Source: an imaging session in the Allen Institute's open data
# Somatostatin cells meet new images: a quiet majority, and three cells that fire when the eye shuts

For an hour, a mouse watched eight photographs it had never seen, and most of the somatostatin (Sst) interneurons recorded in its visual cortex barely took part. They were far from unresponsive. When a film came on at the end, 50 of the 78 cells became about nine times more active. Their weak answers to the photographs also had a direction: they were larger on the second flash of an image than on the first, and they doubled over half an hour.

Two small groups lived by other rules. Four cells were active on a blank screen and were suppressed by the flashes. Three more ignored the pictures and burst when the mouse shut its eye, two of them nearly every time. One genetic label thus covered cells that would deliver inhibition at very different moments.

## The circuit and the experiment

Sst cells are inhibitory neurons that mainly target the dendrites of pyramidal cells. They pool excitation from the surrounding cortex through synapses that strengthen with repeated use, so their inhibition tends to arrive late (Stachniak et al., 2023). They inhibit, and are inhibited by, interneurons that express vasoactive intestinal peptide (VIP). In primary visual cortex, Sst cells generally prefer high contrast and VIP cells low contrast (Millman et al., 2020).

This session, from the Allen Institute's Visual Behavior project, followed one seven-month-old female mouse. Two-photon imaging at about 11 frames per second recorded the calcium indicator GCaMP6f in 32 cells of primary visual cortex (V1) and 46 of the neighbouring lateromedial area (LM), 75 to 300 µm deep. Activity is given as ΔF/F, the rise in fluorescence as a fraction of its resting level. An "event" is a detected calcium transient, which probably reflects a short burst of spikes.

An image flashed for 250 ms every 750 ms, and the mouse earned water by licking when the image changed. Occasionally a flash was omitted. The mouse had learned the task with other pictures, and this was its first day with these. Five minutes of grey screen came before and after the task, followed by ten showings of a 30-second film.

The mouse detected 65 of 78 changes in the first half hour and only 5 of 174 in the second. After minute 36 it did not lick again during the task. It rarely ran. The cells therefore saw the same images with and without a working animal.

## The film reveals how much the cells can do

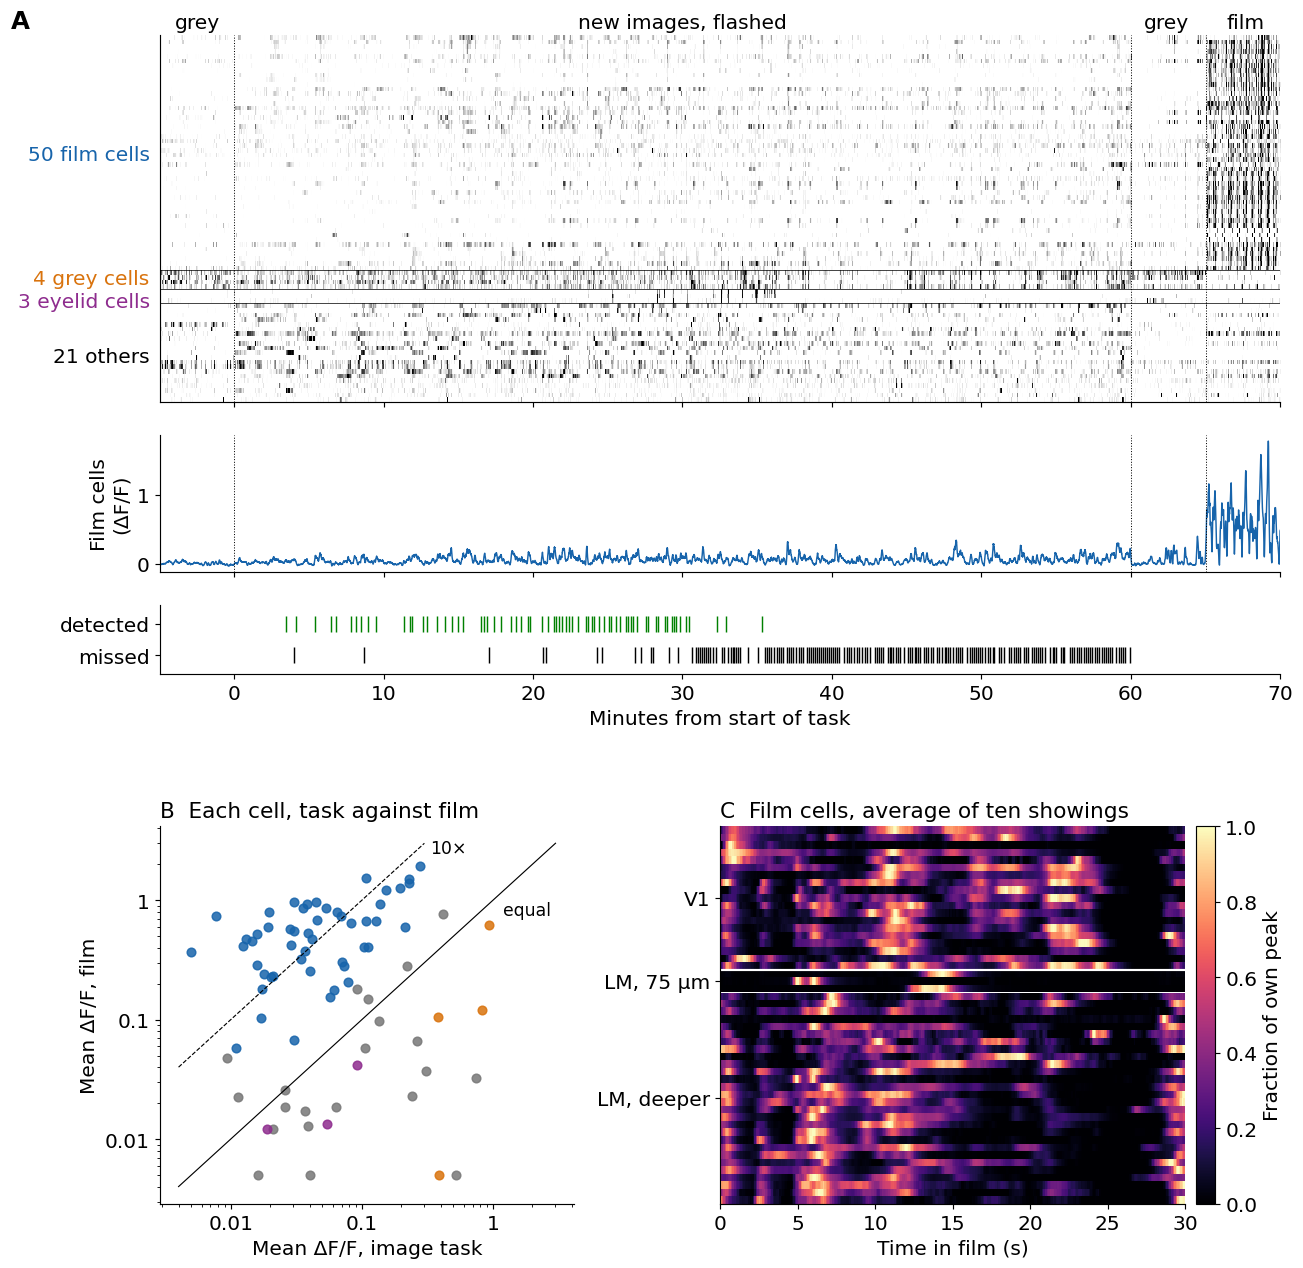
Fifty cells, called film cells here, followed the film repeatably and were at least twice as active during it as during the task. (In panel A each row is a cell, and darker means more active.) Their mean ΔF/F rose from 0.067 to 0.61. The typical film cell produced 1.7 events per minute in the task and 31 in the film, where its events were also 1.7 times larger. It spent 70% of the whole session's inferred activity in those last five minutes. The contrast survives without any sorting of cells: the mean of all 78 rose from 0.12 to 0.42.

The gaps between flashes did not merely dilute the task average. The typical film cell reached 2.3 at its best moment of the film and only 0.29 for its best image, both measured on repeats not used to choose them. Nor does arousal explain the difference. With the mouse still and its pupil in the same middle range, the film cells averaged 0.55 in the film and 0.07 in the task. The response was at full strength on the first showing, which rules out a slow drift.

Film cells grew commoner with depth. They made up 7 of 21 cells at 75 µm, 20 of 31 at 150 µm, and 23 of 26 at 225 to 300 µm. About a dozen cells did the reverse and were less than half as active in the film.

Two mechanisms may contribute. Continuous motion should sustain pyramidal firing, which suits synapses that strengthen with use. Novelty may also hold Sst cells down, because new images drive VIP cells strongly in this task (Garrett et al., 2020), whereas the film had probably been seen in earlier sessions. This recording cannot separate motion from familiarity, or either from the film's different contrast and greater variety of scenes.

## Neighbours share their preferences, and keep them

Film cells in one area tended to rise and fall together (panel C). Their average film responses had a median correlation of 0.36 within an area and 0.12 between V1 and LM. The similarity was about as high for cells at different depths, so it is not light spilling between adjacent cells. Those at 150 µm or deeper were broadly driven, typically staying above a quarter of their peak for 11 of the film's 30 seconds.

The three film cells in the most superficial part of LM were much more exacting. Each was active for only 2 to 3.5 seconds, at the same point in every showing, with peaks of 4 to 9 ΔF/F. Their responses correlated at 0.93 from one showing to the next, against 0.65 for the typical film cell.

Responses to the photographs were sparse but specific. On an average flash, about 3% of film cells produced an event. Even so, 47 of the 78 cells distinguished the images: 36 film cells and 11 others. A typical selective cell gave more than half its best response to just two of the eight. A selective film cell produced an event on only 14% of the early flashes of its favourite.

Preferences largely survived the mouse's withdrawal from the task. Tuning in the two half hours correlated at a median of 0.86, and 33 of 47 cells kept the same favourite, where chance would give 8. Some change was probably real, since 43 agreed when the two sets of trials were interleaved in time. In V1, 10 of the 13 selective film cells favoured the same photograph, while those in LM divided among six.

The likely cause of the sharing is that neighbouring Sst cells pool overlapping sets of pyramidal cells and so report on the same patch of the scene. The V1 and LM sites may simply have viewed different patches. The narrow LM cells may draw on a much smaller pool, though three cells make only a hint, and three of the four at that depth in V1 were broadly driven.

## Responses double over the first half hour

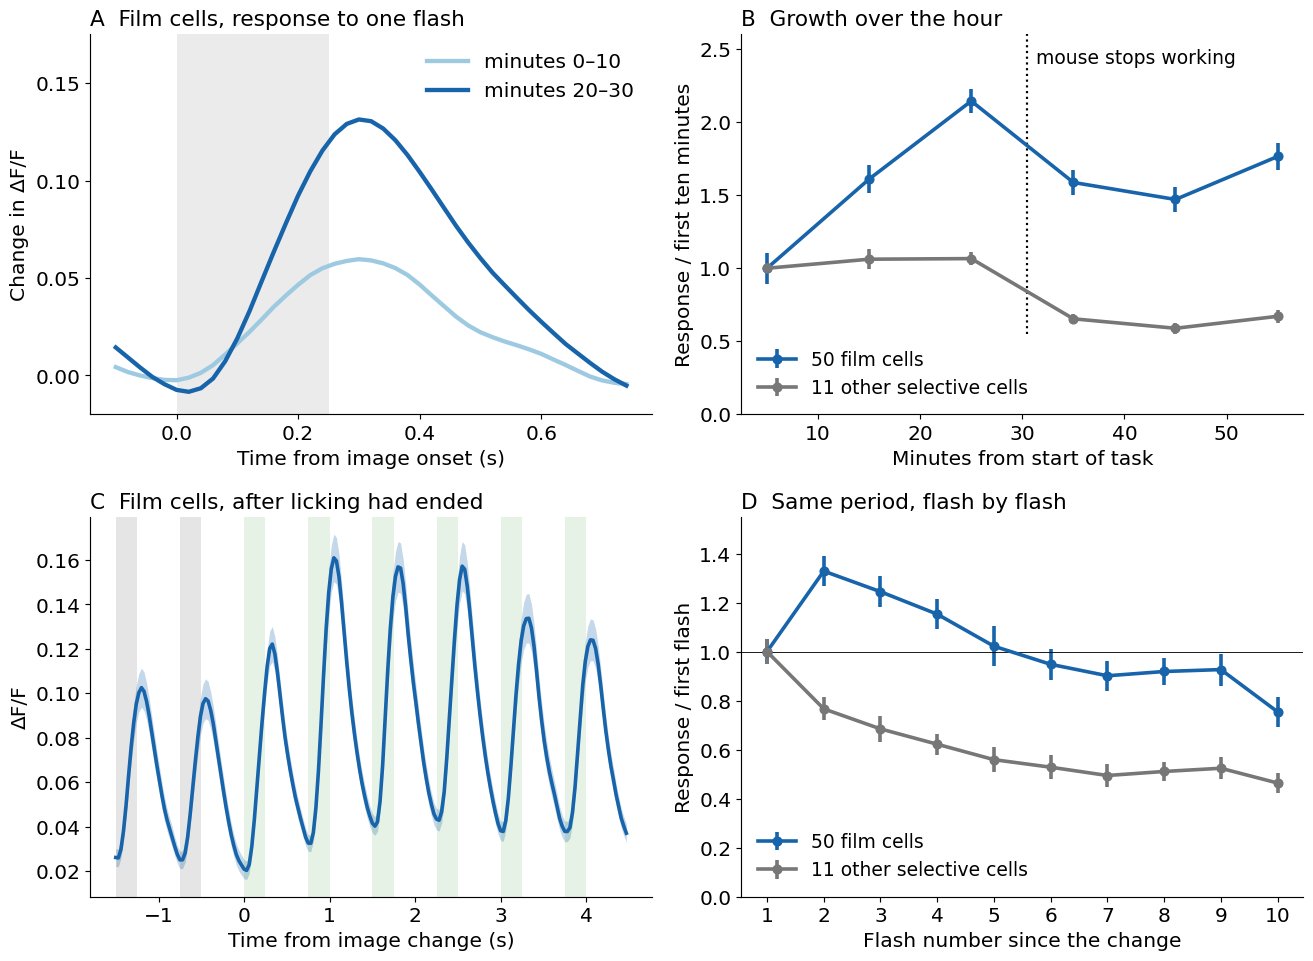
The film cells' response to a repeated flash rose from 0.052 in the first ten minutes, which held only 18 runs of an image, to 0.111 in minutes 20 to 30 (panels A and B; shaded bars mark flashes, error bars are standard errors). That is a factor of 2.1, with a 95% interval of 1.8 to 2.7. Forty of the 50 cells increased, and the growth appeared for seven of the eight images. It was 2.6-fold in V1 and 1.9-fold in LM. The summed response of the 11 other selective cells, dominated by a few strong ones, rose by a factor of only 1.07.

The mouse was working throughout this period, and its pupil shrank by about 5%. The upward trend was unchanged after allowing for pupil size, running, licking, reward and gaze. Resting fluorescence did creep up, by a median of 9%, but the cells that brightened least grew as much as those that brightened most (2.2-fold and 2.1-fold).

The growth was not steady over the whole hour. When the mouse gave up and its pupil narrowed by about a quarter, both groups lost roughly a third of their response. The film cells nevertheless ended the hour at 1.8 times their starting level, while the other selective cells ended at 0.67. Arousal or engagement seems to set a gain common to both, with a slower increase added in the film cells.

Sst cells in layer 4 of V1 are known to become more active over days as a grating grows familiar (Hayden et al., 2021). The growth here may be the first half hour of a similar process, through stronger excitation of Sst cells or fading inhibition from VIP cells. A general rise in excitability would also fit, because the typical film cell's event rate with no image at all doubled too, from 0.6 per minute on the opening grey screen to 1.2 on the closing one. Exposure to each image could not be separated from elapsed time, and no familiar image was shown for comparison.

## The second flash beats the first

A cell that adapts should respond most to the first flash of a changed image. The 11 other selective cells did so as a group, losing 23% by the second flash. The film cells instead gained 41%, across 242 changes. Thirty-seven of the 50 leaned this way; 18 did so significantly, and only one significantly preferred the first flash. Their chance of producing an event rose from 3.9% to 6.5%, so the gain is more than leftover calcium adding up.

In a working mouse, the second flash coincides with licking and water, which offers an easy explanation. But the gain was still 33% across 136 changes after all licking had ended, when the pupil barely reacted to a change (panels C and D). It had been 48% while the mouse worked. The response returned to its first-flash level by the fifth flash, three seconds after the change, and then sank below it.

The film cells did register the change at once: its first flash drew about 45% more than the last flash of the old image. But they peaked about a second after the change, well after the mouse's median reaction time of 0.44 s, so their strongest inhibition would fall on an image already noticed. Sst cells that sensitise and others that depress have also been found during sustained stimulation, with the sensitising kind in the minority at 32% (Heintz et al., 2022).

Facilitating synapses are the obvious candidate. An omitted flash lengthens the pause to 1.25 s and should let facilitation fade. Allowing for the decay of calcium left by earlier flashes, the response after such a gap was indeed about 16% smaller than usual, and it recovered on the next flash. That fits facilitation without proving it. Another guess is that the change itself briefly recruits inhibition, perhaps from VIP cells, which masks part of the first response.

## Four cells prefer a blank screen

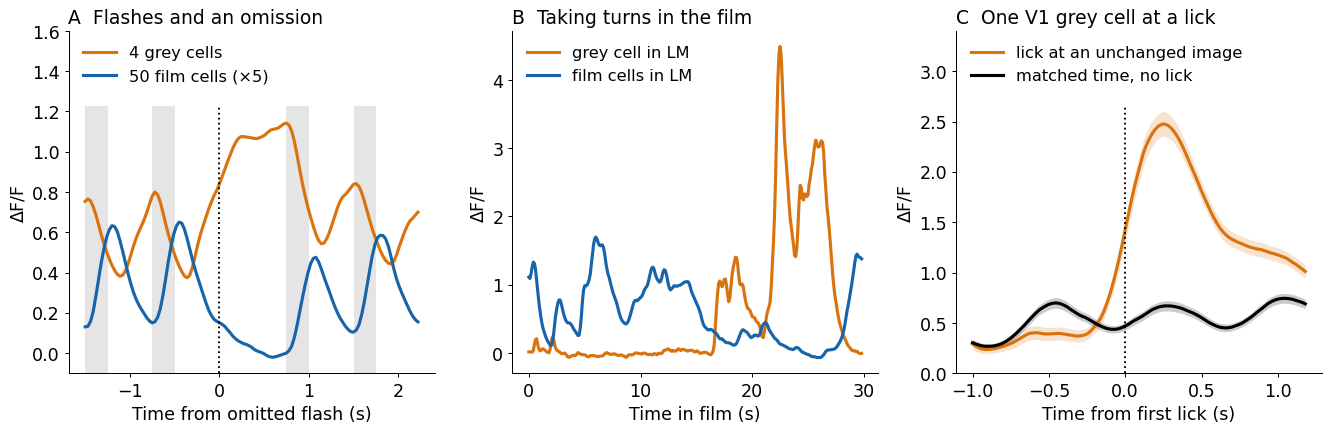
Three cells in V1 and one in LM ran in opposite phase to the majority. On the opening grey screen they produced 17 to 47 events per minute, against 0.6 for the typical film cell. The average flash pushed these grey cells down to a trough about 0.4 s after its onset, and they climbed back until the next one arrived. A fifth cell, in LM, shared both traits but did not rise during omissions.

When a flash was omitted the four stayed high, averaging 1.09 against 0.56 after an ordinary flash (panel A). Only two other cells rose significantly during omissions, both slightly, while 54 fell. No prediction of the missing image is needed to explain this. Cells that are active on grey, and suppressed by images, will do the same when the suppression fails to arrive.

During the film, three of the four were active mainly when the film cells of their own area were quiet, their average responses correlating at −0.53 to −0.64. The LM cell was almost silent through the first half of each showing and surged as its neighbours fell away (panel B). All four also tracked pupil size during the task, with correlations of 0.27 to 0.55, against 0.07 for the typical film cell.

This profile resembles that of VIP cells viewing familiar images, which ramp up between flashes and during omissions. With new images, VIP cells lose that pattern (Garrett et al., 2020), but these four showed it on the first day. They may be inhibited by the film cells or by some other image-driven interneuron. Simple opposition is not the whole account, however: slow fluctuations of the two groups were positively correlated during the task (0.25), probably through shared arousal.

## Little foretells a lick

While working, the mouse often licked at an image that had not changed. These errors show what accompanies an action when the screen offers nothing new. The mouse licked at 158 of 865 repeated flashes that followed a pause in licking.

Allowing for image, pupil and timing, the film cells were no different in the 0.75 s before those flashes. The grey cells were about a quarter less active than usual (p = 0.01), a tentative effect that no single cell showed convincingly. The whole population predicted an error on held-out trials with a score of 0.60, where 0.5 is chance and 1 is perfect. Image identity, pupil size, time in the session and time since the last lick together scored 0.74, and adding the cells did not improve on that.

The act itself was clearly marked. Three of the four grey cells rose at the lick, and one in V1 jumped by 1.9 ΔF/F (panel C). Its rise began 0.1 to 0.2 s before the tongue touched the spout, at about the same moment as a twitch of the running wheel. Wheel movements without licking did not drive it, though there were only 21 of those. The timing suggests a motor or neuromodulatory signal that arrives with the movement.

## Three cells fire when the eye shuts

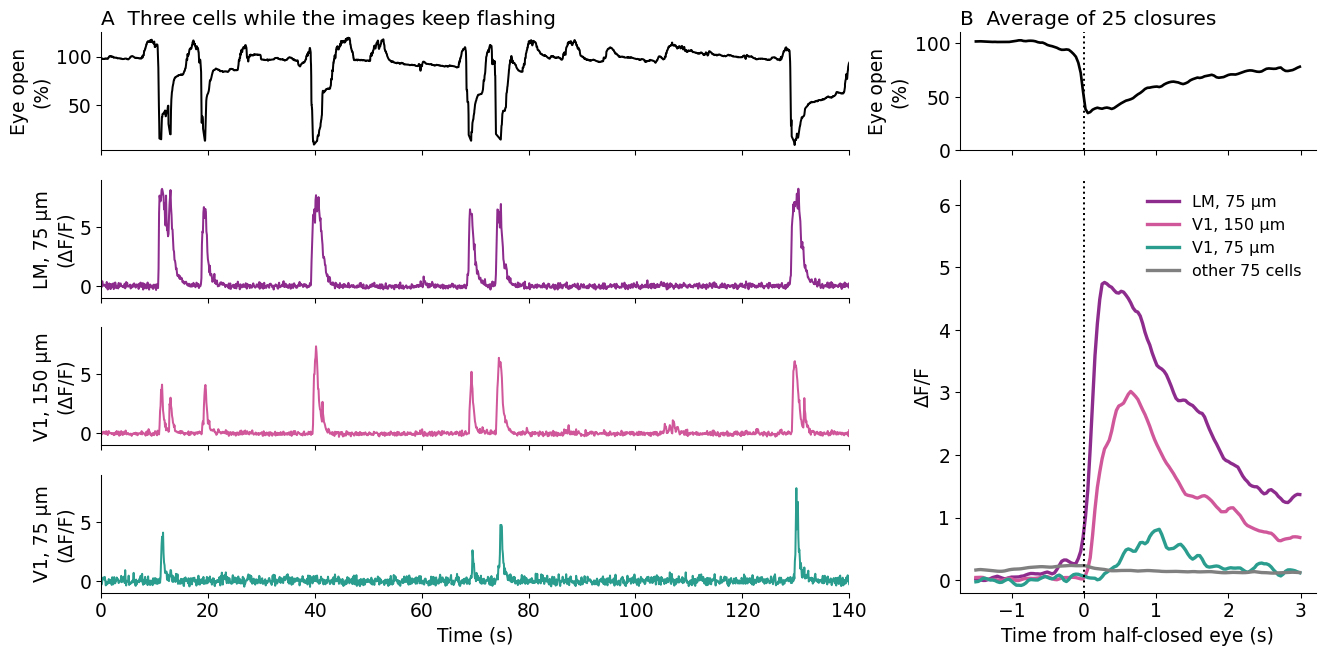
The visible area of the tracked eye fell below half its usual size in 25 episodes, for about 43 seconds in all. These are taken here as closures, though a paw covering the eye could look the same. Twenty-two came between minutes 23 and 37, around the time the mouse abandoned the task.

One cell in LM burst at all 25 closures, and one in V1 at 21. Their average peaks were 4.8 and 3.0 ΔF/F, whereas even their best photograph drew a mean of only 0.04. The time within 1.5 s of a closure made up 3% of the session and held 86% and 88% of their inferred activity. They reached half their peak about 0.1 and 0.2 s after the eye was half shut. A third cell, also in V1, joined later and on only eight closures, all lasting more than a second. Most of its bursts came with the eye open.

The two main cells lay in different areas, yet their activity correlated at 0.80, the highest of any pair during the task. Away from closures the correlation was 0.03. Without a record of the eye, they would have looked like a private assembly spanning V1 and LM.

The bursts are unlikely to be an optical artefact. Other cells in the same fields typically did not change. Lick bouts displaced the tissue more than closures did and evoked almost nothing in these three. The two main cells also responded to closures on the grey screen and to the single one during the film, so the bursts needed neither the flashes nor the task.

One guess is that these cells respond to large-scale darkening of the retina, which the brightness-matched photographs would hardly provide. A touch or motor signal tied to squinting or grooming would fit as well, and 19 of the 25 closures came within two seconds of contact with the spout. Darkening the screen while the eye stays open would tell these apart.

## What the session suggests

In this mouse, the main body of Sst cells responded weakly to new images. Their response peaked on the second flash after a change, faded with further repeats, and doubled over the first half hour. If their calcium reflects their output, pyramidal dendrites received least inhibition from them in the first minutes with the new pictures, which might favour learning. No pyramidal or VIP cells were recorded, so that consequence is untested.

The groups described here are defined by activity alone. Molecular subtypes of interneurons differ in how they follow brain state (Bugeon et al., 2022), and this mouse line also labels a few percent of fast-spiking, parvalbumin-expressing cells (Hu et al., 2013). The grey cells and eyelid cells could therefore be rare Sst types or strays from another class. The fractions also describe only cells active enough to be detected. The eyelid cells show how easily a neuron can be counted as nearly silent when the thing it responds to is seldom on offer.

